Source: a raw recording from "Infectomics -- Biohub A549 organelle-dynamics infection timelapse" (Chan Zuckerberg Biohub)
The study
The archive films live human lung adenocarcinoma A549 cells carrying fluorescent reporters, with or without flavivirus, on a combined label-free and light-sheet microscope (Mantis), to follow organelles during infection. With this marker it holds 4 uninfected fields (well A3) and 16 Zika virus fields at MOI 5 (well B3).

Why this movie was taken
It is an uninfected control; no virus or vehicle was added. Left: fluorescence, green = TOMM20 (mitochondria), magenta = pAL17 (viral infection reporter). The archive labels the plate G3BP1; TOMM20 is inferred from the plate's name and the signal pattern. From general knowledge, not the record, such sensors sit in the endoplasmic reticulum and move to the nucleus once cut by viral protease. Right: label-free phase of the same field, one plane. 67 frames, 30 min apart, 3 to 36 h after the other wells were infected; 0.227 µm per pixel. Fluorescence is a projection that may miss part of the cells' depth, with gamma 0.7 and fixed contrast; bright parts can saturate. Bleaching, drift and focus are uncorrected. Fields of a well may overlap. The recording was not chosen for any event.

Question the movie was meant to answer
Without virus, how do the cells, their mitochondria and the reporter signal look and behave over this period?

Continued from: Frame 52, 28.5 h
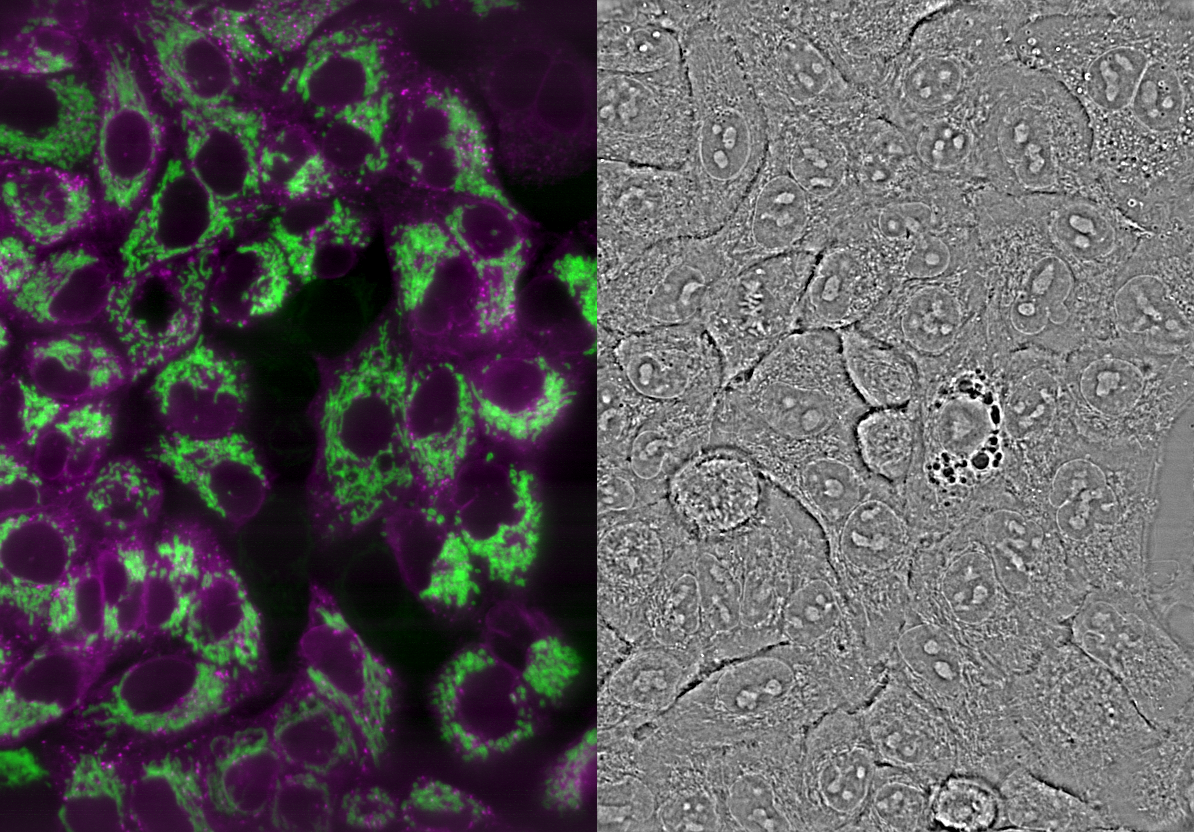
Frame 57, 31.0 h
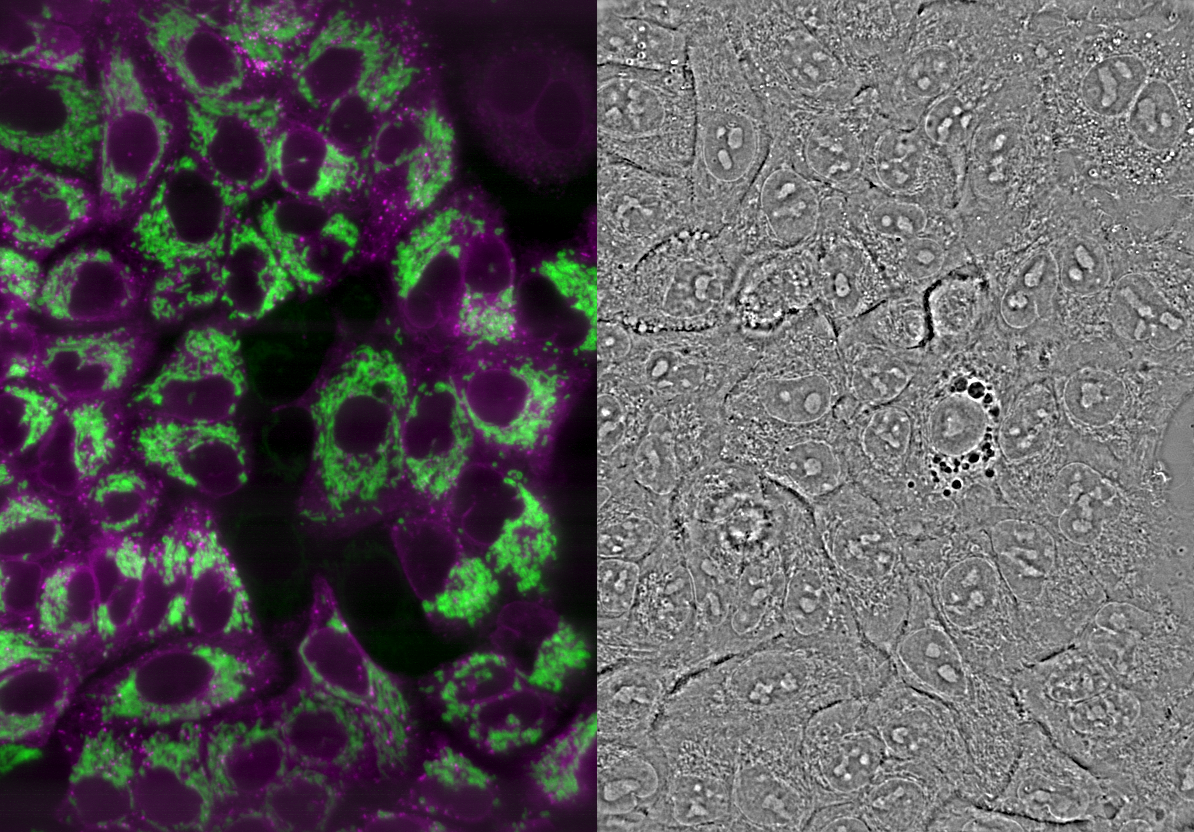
Cells in the same sheet leave mitosis at very different speeds. The labelled cell near the open gap is a sphere at 29.0 h and two blebbing daughters by 29.5 h, which flatten around separate nuclei by 31.0 h. A second nearly unlabelled cell contracts at 29.5 h, shows bar-like structures, probably chromosomes, at 30.0 h, and is two blebbing bodies by 30.5 h.

Two others lag. The cell that broke down its nucleus while flat shows a chromosome band across its centre at 30.0 h and is still round at 30.5 h, with mitochondria around a dark centre. By 31.0 h its outline is blebbing and its centre has filled in, probably as it divides. The cell round since 27.5 h remains spherical through 29.5 h and turns ragged at 30.0 h, about 2.5 h after rounding. By 30.5–31.0 h its mitochondria lie in two groups on opposite sides of a dark centre, as if shared between two daughters stacked over each other, although no clear pair is resolved yet. Because neighbours finish within about an hour, a cell-specific delay, perhaps at the spindle checkpoint, seems likelier than general stress.

The earlier unlabelled daughters flatten around nucleoli. The dark bodies of the vesicle-bearing cell persist, and no sustained nuclear reporter rise appears.

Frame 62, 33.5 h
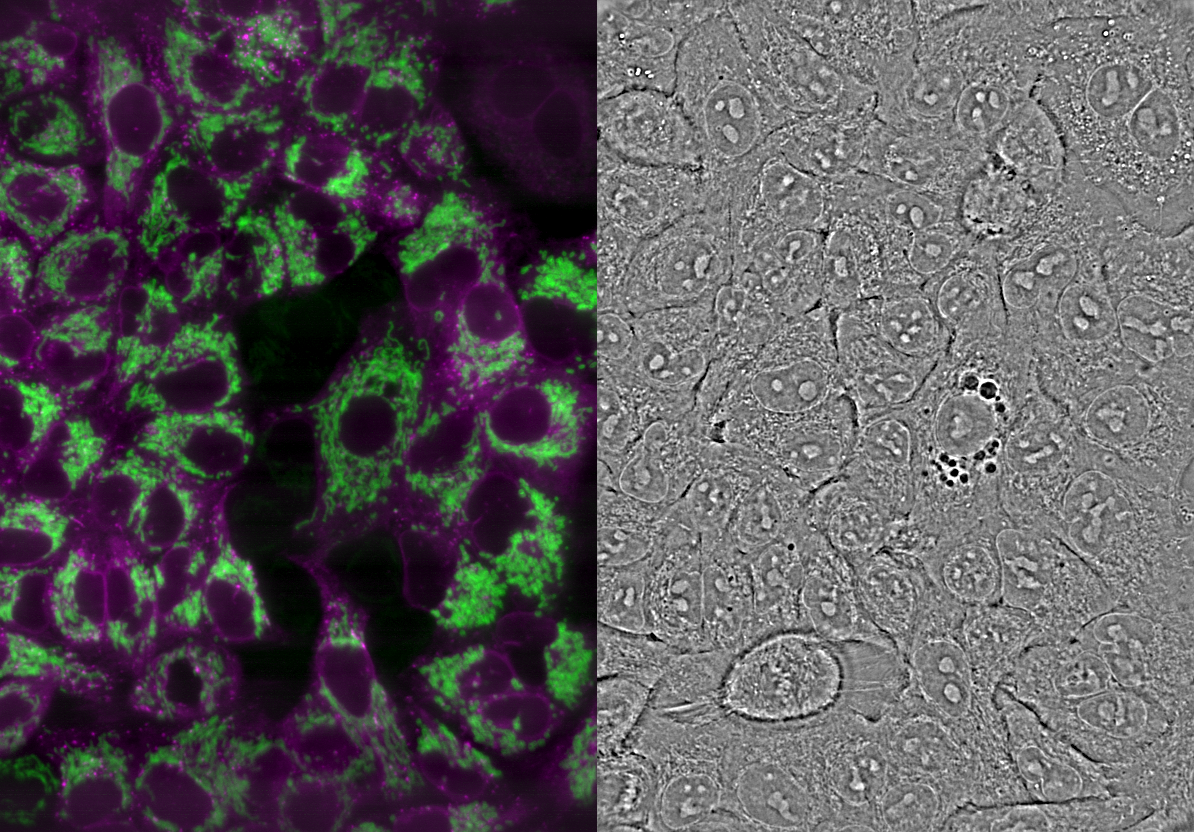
Division moves into the unlabelled cells beside the strand, then returns to labelled cells. Two nearly dark neighbours contract together by 32.0 h and are spheres by 32.5 h. Daughters with nuclei occupy both sites by 33.5 h, one pair still ragged. Their synchrony fits sister cells, but chance is possible. As they round, the strand-bearing labelled cell pushes its reporter-lined process toward the vesicle-bearing cell, probably using vacated substrate.

A labelled cell at the upper edge rounds by 32.5 h and is two blebbing daughters by 33.0 h. The large lower cell is faster into mitosis: spread with a nucleus at 33.0 h, by 33.5 h it has rounded, its mitochondria ring an irregular dark centre, and retraction fibres mark its old footprint.

Both laggards prove to have divided. The blebbing one becomes two flattening bodies by 31.5 h. At the site of the cell that had stayed round longest, two nuclei lie side by side by 32.5 h, nucleoli form in both, and mitochondria line the border between them; its daughters were probably stacked until they spread. In the vesicle-bearing cell, mitochondria extend into longer peripheral filaments while the dark bodies regroup. Non-dividing nuclei gain no sustained reporter.

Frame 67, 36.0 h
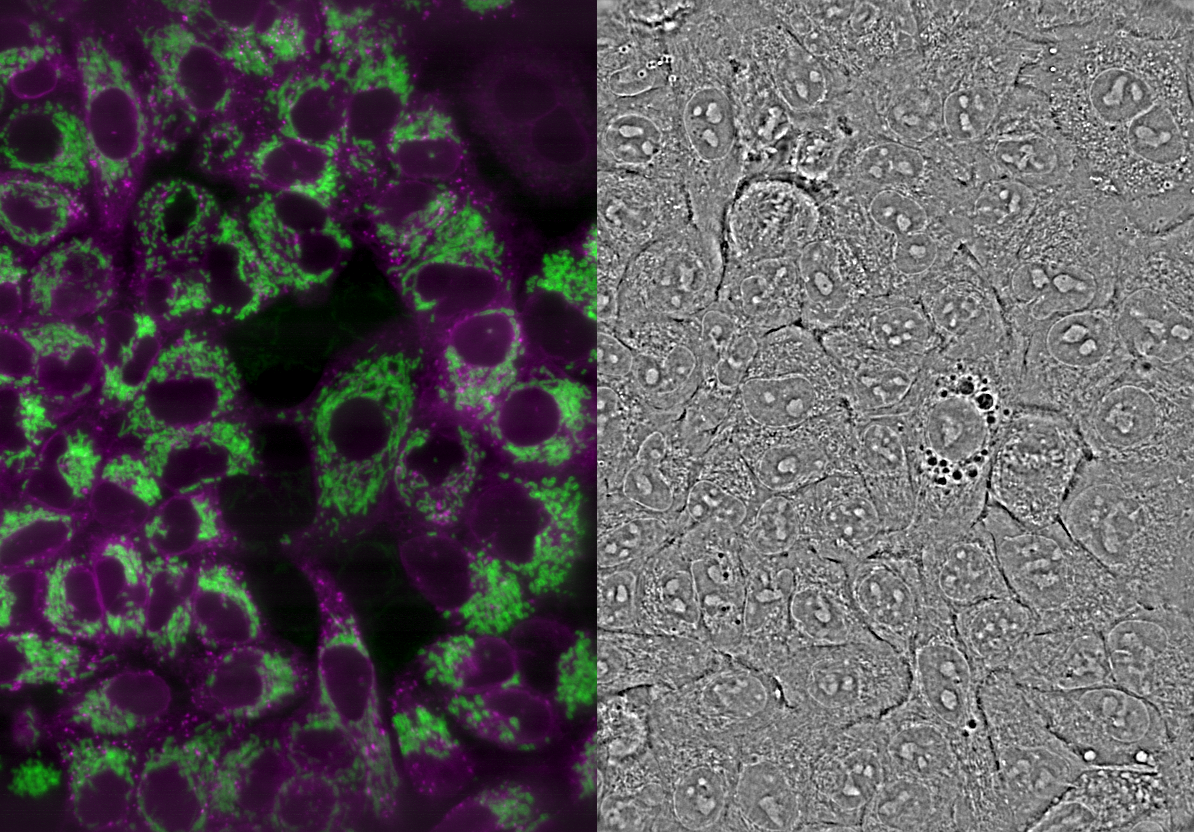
The sheet is still cycling as the movie ends. The large lower cell cleaves into two spheres by 34.0 h, and its daughters are flat around separate nuclei by 35.0 h. The ragged upper-edge pair also settles into the sheet.

Three cells then pass into mitosis. One in the upper crowd still has a large nucleus at 35.0 h; by 35.5 h phase shows condensed chromosomes, and at 36.0 h it is rounded, with short mitochondria around an irregular dark centre. The cell just above it is further on: it has bar-like chromosomes in a dark centre at 35.5 h and is two blebbing bodies, each with its own mitochondria, at 36.0 h, so it is most probably dividing rather than dying. The neighbour of the vesicle-bearing cell follows between 35.5 and 36.0 h, its margins tightening as its nucleus loses its outline, probably at envelope breakdown.

The vesicle-bearing cell draws its mitochondria back around the nucleus. Its dark bodies remain, the largest still about 3 µm across, with many smaller ones scattered beside them.

Across 33 h without virus, cells divide and fill gaps; nuclear rims and haze persist, with no sustained nuclear reporter accumulation.

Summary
Uninfected A549 cells keep cycling and spreading, and the sheet fills in as a result. At 3 h they form an incomplete monolayer. Divisions come in loose waves (about 3–8.5, 11–16.5, 20–22.5 and 24.5–36 h), with lulls around 9–10.5, 17–19 and 23–24 h. Dividing cells usually go from spread to rounded within about 30 min, their mitochondria scatter as short pieces around a dark centre, and two daughters usually appear within the next hour and re-form nuclei soon after. Mitochondria then gather beside the nucleus, probably through microtubule transport toward the centrosome. Neighbours sometimes enter mitosis almost together, perhaps as sisters.

Daughters and interphase cells spread into free substrate: cell-free area in view falls from roughly 3,300 µm² at 3 h to 980 at 17 h and 170 at 26.5 h, and none is left by 33.5 h. Interphase mitochondria keep switching between perinuclear rings and outward filaments. The reporter stays as puncta, cytoplasmic haze and nuclear rims, consistent with ER and its continuous nuclear envelope. It rearranges briefly at mitosis, probably as nuclear envelopes break down and re-form.

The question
The movie answers most of it for this field. Most cells remain healthy: they divide and rebuild mitochondrial networks from 3 to 36 h, with only a few ambiguous granular bodies. No non-dividing cell shows sustained nuclear reporter accumulation. Over nuclei ringed by mitochondria the reporter is about 0.6–0.7 times as bright as just outside them throughout, and only 2 of 150 measurements (the same cells recur) exceed 1.1. Another uninfected field behaves similarly, with somewhat more exceptions. In one infected field, by contrast, nuclei fill with reporter from about 20 h and most of the few measurable ones exceed their surroundings by 33–36 h, so the sensor can respond and this control does not.

The baseline is not flat, however. Bright reporter signal falls by about half over the movie, as it also nearly does in the second uninfected field, so nuclei look darker late while their ratio to the cytoplasm holds. Bleaching, dilution by division or changing expression could explain that; loss from the nucleus alone could not. Central reporter signal also lingers briefly in daughters (6.5 and 16–17 h), and some cells are almost unlabelled. Projection cannot separate nuclear signal from overlying ER, and fields of one well are not independent replicates.

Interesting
1. One cell fills with round bodies that displace its mitochondria, growing from about 2 µm at 12 h to almost 4 µm at 23.5 h, and it is not seen dividing from 3 to 36 h while neighbours do. They are dark where dense structures are bright, so fluid-filled vacuoles are likelier than lipid droplets, which have a high refractive index (PMC6027917). Enlarged macropinosomes are one candidate: macropinocytosis occurs constitutively in many normal and transformed cells (PMC4329815). Two cells in another uninfected field develop similar bodies, so virus is not needed. I am sure of the growth, fairly sure of the vacuole reading, unsure why the cell does not divide. Test with dextran uptake, LAMP1, BODIPY and EdU.

2. Mitosis length varies: most cells divide within about an hour of rounding, but two in the same part of the sheet took about 2–2.5 h (one rounded at 27.5 h, the other lost its nucleus at 28.5 h). Both divided in the end, as two bodies by 31.5 h in one and two nuclei by 32.5 h in the other. A checkpoint delay from misaligned chromosomes is possible; light damage is not excluded. I am sure of the delay, unsure of its cause. Test with H2B imaging every 2 min, Mps1 inhibition and lower light dose.

3. A large, almost unlabelled cell near the field edge appears to hold two adjacent nuclei at 17, 26.5 and 36 h. A bright line, also lined by reporter, separates them only where the nuclear rims press together, and no cell border visibly continues beyond it. It may be binucleate after failed cytokinesis. It is not seen dividing, but failed division need not stop the cell cycle (PMC554097). My confidence is moderate, because two flat cells could look alike. Test with membrane and DNA labels, and p21 staining.

